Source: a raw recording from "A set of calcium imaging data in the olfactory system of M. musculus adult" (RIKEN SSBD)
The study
Two-photon GCaMP imaging in living adult mice at several stages of the olfactory system (sensory neuron cell bodies, their axon terminals in glomeruli, mitral/tufted cells). The collection compares activity during nasal airflow (natural breathing, artificial sniffs or continuous flow) and during odors at several dilutions.

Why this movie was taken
It is one trial of many, not chosen for what it shows, and may be uneventful. It films the olfactory bulb, mitral/tufted cells (dendrites in glomeruli, inferred), with octylamine 1:100 (inferred from the file label) under continuous airflow in place of sniff pulses (also inferred); the odor itself may be pulsed. The series also has trials with periodic airflow, one artificial sniff per 0.6 s. Both panels show the same 509 x 24 µm strip, 0.66 µm per pixel. Top: GCaMP fluorescence in gray, lightly smoothed. Bottom: dF/F against the mean of 47-52 s, blurred by 4 µm: black no change, red +30%, yellow +80%, white +150% or more, blue -25%, cyan -50%. There are 207 frames, 0.106 s apart, each the mean of 3 scans, covering 47.0-68.8 s of a 76 s recording. Stimulus times were not recorded; odor onset near 54 s is only inferred from signals in sampled trials of the series. Motion, bleaching and detector offset are uncorrected, and the thin strip shows only part of any structure.

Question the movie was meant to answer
Does calcium in this strip change around the presumed odor period under continuous airflow, and if so when, where, in which direction and with what time course?

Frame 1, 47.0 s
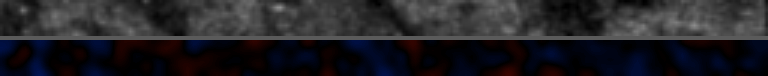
Mitral and tufted cells, the output neurons of the olfactory bulb, are resting here before the presumed odor. The strip probably crosses their apical dendritic tufts: GCaMP outlines four or five brighter patches, roughly 50 to 110 µm wide and separated by dim gaps. That is the size expected of glomeruli, with the gaps perhaps being vessels or periglomerular tissue with little indicator.

In the mouse, each glomerulus collects axons from sensory neurons carrying one receptor type, and their glutamate depolarizes the tufts, letting in calcium that GCaMP binds and reports. Periglomerular and short-axon cells can inhibit both the axon terminals and the tufts, so an odor may raise calcium in some glomeruli and lower it in others. Sensory neurons also respond to airflow itself, and sniffing normally packages their input into bursts. Continuous flow removes that imposed rhythm, so the trial asks how octylamine, an amine, drives the output cells without it.

Calcium now sits close to its baseline: dF/F shows only weak, scattered rises and dips that do not follow whole patches, more like detector noise or slight motion than a glomerular response. Because this frame falls inside the baseline window, it cannot show how active the cells are in absolute terms.

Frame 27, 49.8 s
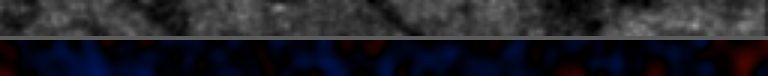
The tufts remain at rest, with no sustained change before the presumed odor, but their resting calcium fluctuates glomerulus by glomerulus, by only a few percent. The patch just before a dim oblique gap dips weakly near 47.4 s and rises near 48.8 s. The leftmost broad patch rises near 48.0 s and falls by 48.4 s, while the patch at the far end varies on its own schedule. The swings tend to fill one patch and stop near its edges, which detector noise alone would not do.

Elsewhere, mitral and tufted cells sharing a glomerulus fire together spontaneously, coupled by gap junctions and glutamate spillover, with external tufted cells bursting. Such shared activity, perhaps with airflow-driven sensory input, could explain these swings. Their differing timing argues against a uniform brightness drift, but not local motion. By 49.8 s most have faded, so they set the background that any odor response must exceed.

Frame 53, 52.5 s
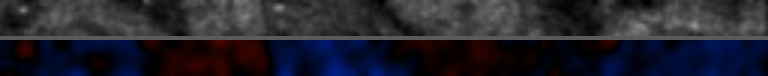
The mitral and tufted cells stay active before the presumed odor, with small glomerulus-wide swings that are probably shared spontaneous bursts. The patch just before the oblique gap rises to about +14% near 50.7 s, its neighbors rise weakly with it, and it is back near baseline by 51.1 s, as the far-end patch peaks near +7%. Calcium that climbs and clears within about half a second suggests a short shared burst of spikes, perhaps led by external tufted cells.

The same patch then sits about 5-10% below baseline from 51.5 to 52.5 s. Reduced tonic firing or periglomerular inhibition could explain this, but so could a baseline slightly raised by its own burst. At 52.5 s its neighbor rises slightly while it stays low, with a sharp border between them, as expected of separately driven glomeruli. No 0.6 s rhythm appears in any tuft, whereas in the series' periodic-airflow trials most of these tufts cycle by roughly 20% either way before odor. The flow here therefore seems steady, with no visible drive from breathing. No sustained, odor-like response has appeared.

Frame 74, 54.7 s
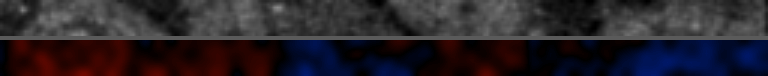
The mitral and tufted cells keep firing in brief glomerular bursts of about +10%, and nothing yet stands out as an odor response, although the presumed onset near 54 s has passed. The far-end patch rises as a whole at 52.9 s and has fallen below baseline by 53.2 s, just as the patch before the oblique gap peaks; that one is near baseline by 53.6 s. Glomeruli taking turns fit separate local circuits, each synchronizing its own tufts, better than a common airflow drive.

The far-end tufts are low both before their burst and, mostly, from 53.2 s onward. Since this begins before the presumed odor, it is unlikely to be odor-evoked inhibition. It is more likely the quiet level between bursts, seen against a baseline that includes bursts; the same could hold for the earlier dip in the patch before the gap.

At 54.7 s the leftmost patch and its neighbor rise together by about 5-6%. The timing would suit octylamine, but earlier swings were about as large, so only persistence would distinguish them.

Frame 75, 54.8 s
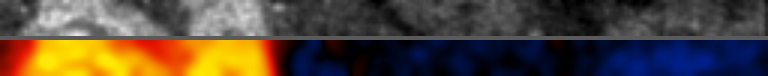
Mitral and tufted cell tufts in the leftmost patch and its neighbor are now strongly excited: within one frame, about 0.1 s, dF/F jumps from about +5% to about +70% across both, well above the earlier bursts. The weak rise at 54.7 s, which could not then be told from a burst, was probably the foot of this response.

Octylamine is the likely drive. Sensory axons tuned to it would release glutamate together, and external tufted cells could amplify that input into a steep, tuft-wide calcium rise. An unusually large spontaneous burst remains possible until persistence is seen.

The two patches rise together and the dim strip between them rises less, fitting two co-tuned glomeruli or one shadowed by a vessel. Activity stops sharply at the neighbor's far edge, so local input explains it better than a strip-wide shift in focus. Beyond that edge, the tufts stay near or slightly below baseline; the far-end dip predates this jump and is not evidence of lateral inhibition.

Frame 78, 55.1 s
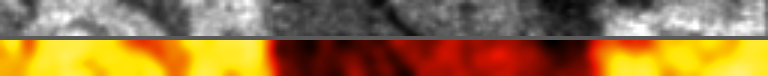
Octylamine-like excitation now recruits the output cells glomerulus by glomerulus. The first two tufts pass +100% at 54.9 s and only ease by 55.1 s. The far-end tuft is still below baseline at 54.9 s, then climbs to about +30% and +80% in the next two frames, some 0.2 s behind. Tissue at the strip's near edge also rises late, perhaps part of another glomerulus.

A rising odor concentration would probably drive the most sensitive receptor types first. Slower sensory input or early periglomerular inhibition could also delay the far-end tuft, whose low calcium beforehand resembles its earlier quiet level. Near-simultaneous large rises in separate glomeruli make a chance spontaneous burst less likely, though persistence is still untested.

The central tuft, just beyond the oblique gap, drops to about -12% at 54.9 s, lower than at any time before the odor, then jumps to about +23% by 55.1 s, more than twice its largest earlier swing. A dip just after the leaders fire suggests brief inhibition between glomeruli, perhaps through short-axon cells, before its own odor drive arrives; calcium alone cannot show which cells cause it. The tuft on the near side of the gap rises only to about +10%. The glomerular borders stay put, which argues against lateral motion.

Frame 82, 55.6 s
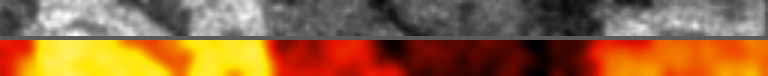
The octylamine-like response breaks into repeated bursts rather than a plateau. The leftmost tuft and its neighbor fall from about +85-90% to +30-35% by 55.4 s, begin recovering unevenly at 55.5 s, then jump together back to about +90% at 55.6 s, some 0.7 s after their first jump. This recurrence supports sustained odor drive over a single large spontaneous burst. Odor delivered in pulses would pace it most directly, since this rhythm was absent before the odor. External tufted cell bursting, cut short by intrinsic currents and periglomerular inhibition, could also chop steady input, and one interval cannot establish a rhythm.

The other tufts follow later. The central tuft reaches about +50% at 55.2-55.3 s and is near +10% by 55.6 s; at about five times its largest pre-odor swing, this is probably a genuine recruitment. Its neighbor across the oblique gap stays near +10-13% and rises to about +27% only as it falls. The far-end tuft peaks near +83% at 55.2 s, then eases to about +45-50%, still waiting for its next rise as the leaders surge. Each glomerulus therefore runs on its own delay, set by its input or local inhibition.

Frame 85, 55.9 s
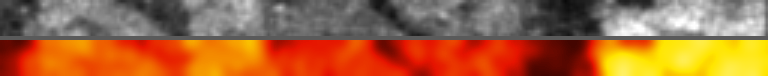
The mitral and tufted cells repeat their burst sequence, with the same glomeruli leading and following. The leftmost tuft and its neighbor peak near +95-105% at 55.7 s, then drop to about +50-60% by 55.9 s. The far-end tuft jumps from +50% to about +90% at 55.7 s, one frame behind them, and stays high as they fall. The central tuft is near baseline at 55.7 s and climbs to about +35% by 55.9 s, while its neighbor across the gap changes little.

Each tuft's second rise follows its first by roughly 0.6-0.8 s. A common rhythm could reach each glomerulus with its own delay, set by receptor sensitivity and periglomerular inhibition. Odor arriving in pulses is the simplest source, because the cells showed no such cycle in the steady airflow before it. Breathing or residual airflow pulses should have been visible then too, unless only odor-laden air drives these cells detectably. Coupled intrinsic bursting under steady odor remains possible. The central tuft's second late rise again points to weak recruitment rather than a chance burst.

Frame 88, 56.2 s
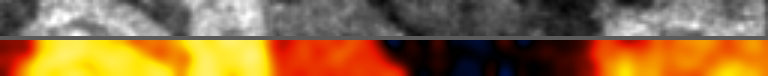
The mitral and tufted cells enter a third burst, so their odor-period activity now looks rhythmic. The leftmost tuft and its neighbor fall to about +30% at 56.0 s, then climb back to about +90-100% by 56.2 s, roughly 0.6 s after their second surge. The far-end tuft falls to about +40% at 56.1 s and turns upward only at 56.2 s, again about one frame behind. This repeating order favors a shared rhythm with glomerulus-specific delays. Its interval matches the series' artificial-sniff period, and it was absent before the odor, so a machine-timed odor pulse fits better than breathing; coupled intrinsic bursting remains possible.

The central tuft falls from about +35% to baseline as the leaders surge. Its own phase of the rhythm could explain this; periglomerular inhibition is possible, but calcium does not go below rest. Its neighbor across the oblique gap instead holds near +35-38%, above its level of half a second ago. That slow climb with little cycling suggests drive that accumulates across pulses, and separates two glomerular circuits again.

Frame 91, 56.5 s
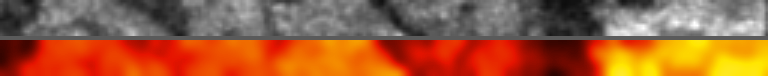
The mitral and tufted cells complete a third burst in the same order, so each glomerulus seems to hold its own phase of a shared cycle of about 0.6 s. The leftmost tuft and its neighbor stay near +85-100% through 56.3 s, then drop to about +40% by 56.5 s, a fall steep enough to suggest that spiking stops abruptly. The far-end tuft jumps to about +90% at 56.3 s, holds for another frame, and is only starting to decline.

The central tuft rises from baseline to about +30% as the leaders fall, its third such late rise, which makes a run of chance bursts unlikely. Later sensory input or release from inhibition driven by the leaders could set this near-opposite phase; calcium alone cannot separate them.

Its neighbor across the gap climbs gradually to about +50%, still without a clear cycle, so its calcium builds from burst to burst. Pulsed odor remains the likeliest pacemaker.

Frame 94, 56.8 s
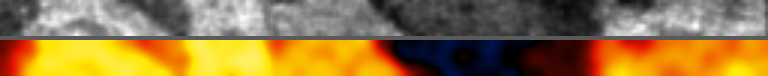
The mitral and tufted cells begin a fourth burst, again about 0.6 s after the last and in the same order. The leftmost tuft and its neighbor bottom out near +25-30% at 56.6 s, jump to about +70-75% a frame later and reach about +85-95% by 56.8 s. The far-end tuft bottoms out near +30% at 56.7 s, then turns upward, still one frame behind. A shared external pacemaker, most simply pulsed odor, still explains this best.

The central tuft falls from about +30% to baseline. Its decline starts before the leaders surge, so inhibition driven by that surge cannot have begun it, though periglomerular inhibition could deepen the trough. The small undershoot is within its pre-odor fluctuation and is no evidence of inhibition below rest.

Just across the oblique gap, the neighbor stays near +57% and then gains to +67%. Its calcium barely follows this cycle, so slow clearance, sustained firing or steadily growing input may be building it up.

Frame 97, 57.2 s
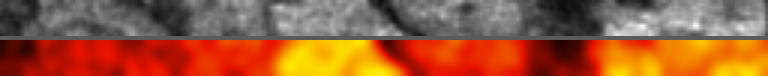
The mitral and tufted cells complete a fourth burst in the same order, while a slower excitation builds in the tuft before the oblique gap. The leftmost tuft is already down to about +75% at 56.9 s while its partner holds near +92%, and they fall to about +26% and +35% by 57.2 s. The far-end tuft reaches about +90% at 56.9 s and eases to +55-60%, still trailing them.

The central tuft climbs from near baseline to about +35-40%, its fourth late rise. It rises while the far-end tuft is still high, so any release from inhibition would have to come from the leaders or local circuits; later sensory input remains equally plausible.

Across the oblique gap, the neighbor gains again as the leaders fall, to about +73%, where it was near +38% a second ago. Late-phase input probably adds to calcium not yet cleared from earlier cycles, although steadily growing drive could look similar.

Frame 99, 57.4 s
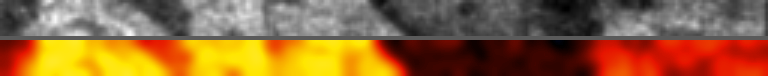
The mitral and tufted cells start a fifth burst on the same cycle, about 0.6 s after the last, while excitation of the tuft before the oblique gap now looks sustained. The leftmost tuft begins first, reaching about +40% at 57.3 s while its partner is still near +30%. Both are at about +77% by 57.4 s. That small lead suggests two separate glomeruli with similar tuning rather than one split by a vessel.

The central tuft empties as they rise, from about +35-40% to near baseline in 0.2 s, and the far-end tuft falls to about +30%, its upturn again lagging.

Across the oblique gap, the neighbor holds near +73% throughout. If its indicator responds like the central tuft's, residual calcium alone should have faded visibly, so continued spiking under strong sensory drive is likelier than slow clearance. Such opposite behavior across one narrow border also argues against breathing-related focus shifts as the main cause.

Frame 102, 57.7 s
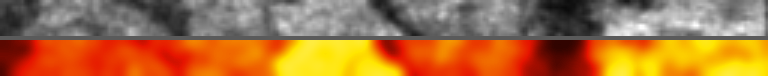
The mitral and tufted cells complete a fifth burst, and each glomerulus again keeps its phase. The leftmost tuft, first to rise, is also first to fall: it is near +65% at 57.6 s while its partner still holds about +80%, and both are near +40-50% by 57.7 s. This strengthens the case for two similarly tuned glomeruli. The far-end tuft jumps from +35% to about +75% at 57.5 s and peaks near +90% a frame later.

The central tuft empties to baseline at 57.5 s, then climbs to about +45-50%, its largest late rise since the first. It starts while the partner and far-end tufts are still near peak, so release from inhibition by those two is unlikely to trigger it. Late sensory input fits better, though the leftmost tuft is already declining.

The dim neighbor edges up to about +85-90% with the central tuft, so its excitation is probably sustained firing with a small late-phase increment, not strictly steady.

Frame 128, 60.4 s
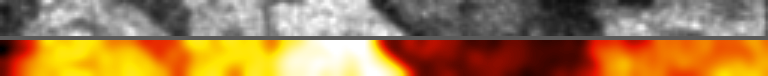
The tuft on the near side of the oblique gap is now driven harder than any other, while the remaining glomeruli run through four more bursts and start another, still about 0.6 s apart. Its calcium climbs from about +85-90% to roughly +145% by 59.5 s, near the display limit. Small late-phase steps of about 15% now ride on this ramp, so it follows the same cycle after all. Continued spiking, fed by slowly accumulating odor or by slow NMDA- or mGluR1-type currents, could produce the slow part.

The leading pair weakens meanwhile: its peaks, above +100% at odor onset, slip to about +75-85%, and its troughs to about +20-25%. Sensory adaptation or growing inhibition would fit. The far-end tuft keeps peaking near +85%, one frame behind, so adaptation is not uniform.

Across the narrow border, the central tuft swings more widely, peaking at about +50% and later +65%, its largest rises yet. It is low when the leading pair is high (58.1, 58.6 s) and up when they have fallen. These preserved phases and the steady interval point to one external pacemaker, probably pulsed odor, acting on glomeruli that adapt or sensitize differently.

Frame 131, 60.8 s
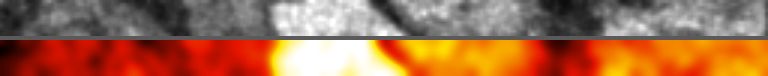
The mitral and tufted cells run through a tenth burst since odor onset, and the order set then still holds about six seconds later. The leftmost tuft and its partner are near +70-75% through 60.5 s, then empty to about +25% by 60.8 s. The far-end tuft jumps from about +53% to +87% at 60.5 s and falls back more slowly, while the central tuft climbs throughout, from about +16% to +63%.

The central rise begins while the leading pair is still near peak, which weakens release from their inhibition as its trigger and favors later sensory input. It is also well above the +30-35% of most early cycles, so this glomerulus is probably being recruited more strongly as odor exposure continues.

Across the oblique gap, the most strongly driven tuft rises from about +135-140% to near the display limit, late in the cycle like the central tuft. It still receives rhythmic input on top of its sustained excitation, and its intense activity clearly does not silence the adjacent central tuft.

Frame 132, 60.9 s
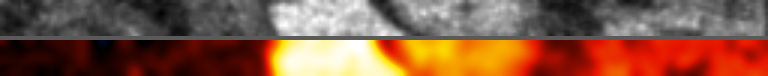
The leftmost pair of tufts now falls deeper than in any trough since odor onset, so their octylamine drive may be weakening. Their calcium drops from about +25% to only +5-10%, with small areas near rest, whereas earlier troughs bottomed out near +20-35%. Odor ending, adaptation, stronger periglomerular inhibition or simply a longer pause before the next burst could all let calcium clear this far. One trough cannot decide; a late or smaller next burst would favor fading drive.

The far-end tuft also falls, from about +54% to +30%, within its usual trailing range. The central tuft stays near +60-65%, so the loss is not strip-wide and a general focus shift is unlikely.

The most strongly driven tuft slips just below the display limit, to roughly +138% on average. This small dip could be its usual cyclic modulation or the start of decline.

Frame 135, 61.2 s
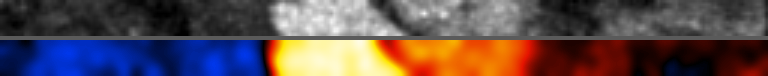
The leftmost pair of tufts misses its next burst, so whatever drove its 0.6 s cycle has weakened or stopped. A surge was due near 61.0 s; instead calcium slides from +5-10% to about -18% by 61.2 s. The far-end tuft follows, from about +30% to near rest. After ten bursts with little change in spacing, an abrupt stop fits the end of a train of odor pulses better than adaptation, which would shrink the bursts further first. The undershoot is several times these tufts' pre-odor fluctuation, so background firing has probably paused too, through afterhyperpolarization or lingering periglomerular inhibition.

The central tuft eases only from about +63% to +52%, whereas it earlier emptied within 0.2 s as the leaders surged. Its indicator can clear fast, so it probably keeps firing, perhaps because the inhibition or pause that normally ends its burst is absent. Across the oblique gap, the strongest tuft holds near +125-130%. Such opposite behavior rules against a strip-wide dimming, and suggests sustained firing that outlasts the leaders' drive.

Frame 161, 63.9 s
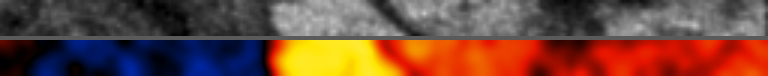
The mitral and tufted cells have left the fast cycle for a slow aftermath in which each glomerulus goes its own way. The leftmost pair sinks to about -26% near 61.6-62.2 s, then recovers to roughly -10% by 63.9 s. A dip lasting over two seconds is probably too long for a single-burst afterhyperpolarization, so lingering inhibition or reduced sensory input is likelier. These tufts varied by only about 5% before the odor, so bursts in the baseline cannot explain most of its depth; their resting activity has probably been suppressed.

The far-end tuft instead climbs from near rest to about +30% by 62.6 s and holds there. An offset rebound, release from inhibition or residual odor could drive this slower firing.

The strongest tuft relaxes only from about +125% to +85%, and the central tuft from +50% to +40%. Since GCaMP cleared quickly from the central tuft earlier, its persistence probably reflects continued spiking. The smooth courses show that the strong 0.6 s cycling has ceased with the bursts, while the opposite directions argue against bleaching or strip-wide focus drift.

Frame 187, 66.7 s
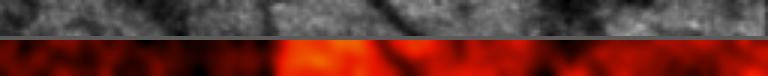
The mitral and tufted cells are converging on rest, their responses fading and their suppression lifting over seconds. The strongest tuft declines smoothly from about +85% to +40%, a half-decay near 3 s. The central tuft earlier emptied in 0.2 s, so indicator clearance alone probably cannot explain this; spiking more likely tapers as residual octylamine leaves the mucus or slow depolarization subsides.

The leftmost pair recovers from roughly -10%, the leftmost tuft crossing its baseline near 65.0 s and its partner about half a second later, and both end about +8%. That lag again separates two similarly tuned glomeruli. Returning background firing as inhibition fades would fit, but the slight overshoot is too small to call a rebound.

The central tuft eases to about +23% and the far-end tuft to about +18%. The far-end activity now outlasts a brief offset rebound, favoring residual odor or sustained depolarization. The 0.6 s cycling has not returned, as expected if the odor rather than the airflow or breathing had carried it.

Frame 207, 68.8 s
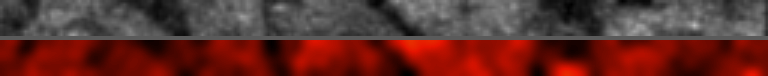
The output cells have lost most of the differences between glomeruli that octylamine probably imposed, and their tufts end at similar, slightly raised calcium. The strongest tuft drops from about +40% to +20-25%, briefly refilling to about +46% near 67.5 s. That rise stops at the tuft's borders, so it may be a small burst on the fading drive. The leftmost partner, near +5-10% until 68.1 s, ends around +14%, consistent with suppression lifting. The central and far-end tufts change little, near +20-25% and +15%.

This shared elevation could reflect residual odor or higher background firing, but the dim gaps between glomeruli are raised by a similar amount, so slow focus or brightness drift is hard to exclude. That weakens an odor-specific reading of the far-end tail.

Overall, calcium did change from about 54.8 s: three glomeruli pulsed strongly, the central one later and at first weakly, and another built sustained excitation. After about 61 s, the leading pair dipped below baseline while others decayed over seconds. The 0.6 s rhythm appeared only between these times, in ten bursts. It was absent in the same airflow before and after, so pulsed odor is its likeliest pacemaker, though odor timing was not recorded.

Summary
Sensory axons of one receptor type excite mitral and tufted cell tufts in each glomerulus, while periglomerular cells can restrain both. GCaMP reports the resulting calcium, here probably in about five glomeruli. From 47 to 54.7 s, their tufts showed small unsynchronized swings, mostly within 10-15%, probably spontaneous. At 54.8 s the leftmost glomerulus and its partner jumped to about +70%, and the far-end one followed some 0.2 s later. These three then fired ten bursts about 0.60 s apart. The leading pair's peaks declined from just over +100% to about +75-80%, with troughs near +20-35%. The central tuft first dipped to about -12%, then pulsed in near-opposite phase, with peaks growing from about +30-50% to +65%. Its neighbor across the oblique gap instead ramped up, reaching about +85% by 57.7 s and +145%, near the display limit, by 59.5 s. Near 61 s the leading pair missed a burst. Its calcium sank to about -26% near 62 s and recovered its baseline around 65-66 s, while the ramping tuft decayed over seconds. By 68.8 s all tufts sat similarly, slightly above baseline. Octylamine, probably delivered in pulses, then its loss, is the likely but unproven cause.

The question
The movie answers this largely. Calcium clearly changes: it rises steeply at 54.8 s, and by 55.1 s the leading pair and far-end tuft are high while the central region responds weakly. The frame at 56.8 s shows the leaders high, the far-end tuft rising, the neighbor intermediate and the central tuft at baseline. At 60.8 s the neighbor is near the display limit and the leaders are in a trough. Decreases appear mainly in the leading pair, from 61.2 to about 64 s, apart from a brief central dip at 54.9-55.0 s. By 68.8 s the differences have mostly gone. A second continuous-flow trial of the same strip shows the same order, ten bursts, ramp and dip, so the pattern is reproducible. Attribution stays uncertain because odor times, airflow and breathing were not recorded; late slow changes could include drift.

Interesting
1. The 0.6 s bursts exist only during the response, not in the same airflow before or after. In the periodic-airflow trials, most of these tufts also cycle at 0.6 s outside it. Odor pulsed at the sniff period is therefore the likeliest pacemaker, since mitral and tufted cells can follow odor fluctuations up to at least 20 Hz [PMC9145232]. Coupled external tufted cell bursting is less likely, and breathing or residual airflow pulses would have to act only through odor. I am confident of the rhythm, less of its source. Recording odor concentration and nasal pressure, then changing the pulse period, would test this.

2. Two glomeruli separated by a narrow gap behave differently: one ramps, the other pulses late. Different receptor sensitivity, slow NMDA- or mGluR1-type currents, or local inhibition could explain it. In the periodic-airflow trials the ramping tuft instead exceeds +110% at its first burst, so airflow pulses may speed its recruitment. The contrast is clear, the mechanism a guess. Imaging axon terminals and tufts together, with a dilution series and local receptor blockers, would separate input from bulb circuitry.

3. The leading pair dips below baseline after its bursts stop, while other tufts stay elevated. This could reflect lingering inhibition or reduced sensory input. The dip recurs in the second trial and far exceeds these tufts' pre-odor fluctuations of about 5%, so I am fairly sure that resting activity is suppressed, but not of the mechanism. Repeated trials with known odor offset, blank trials and GABA receptor blockade would test it.

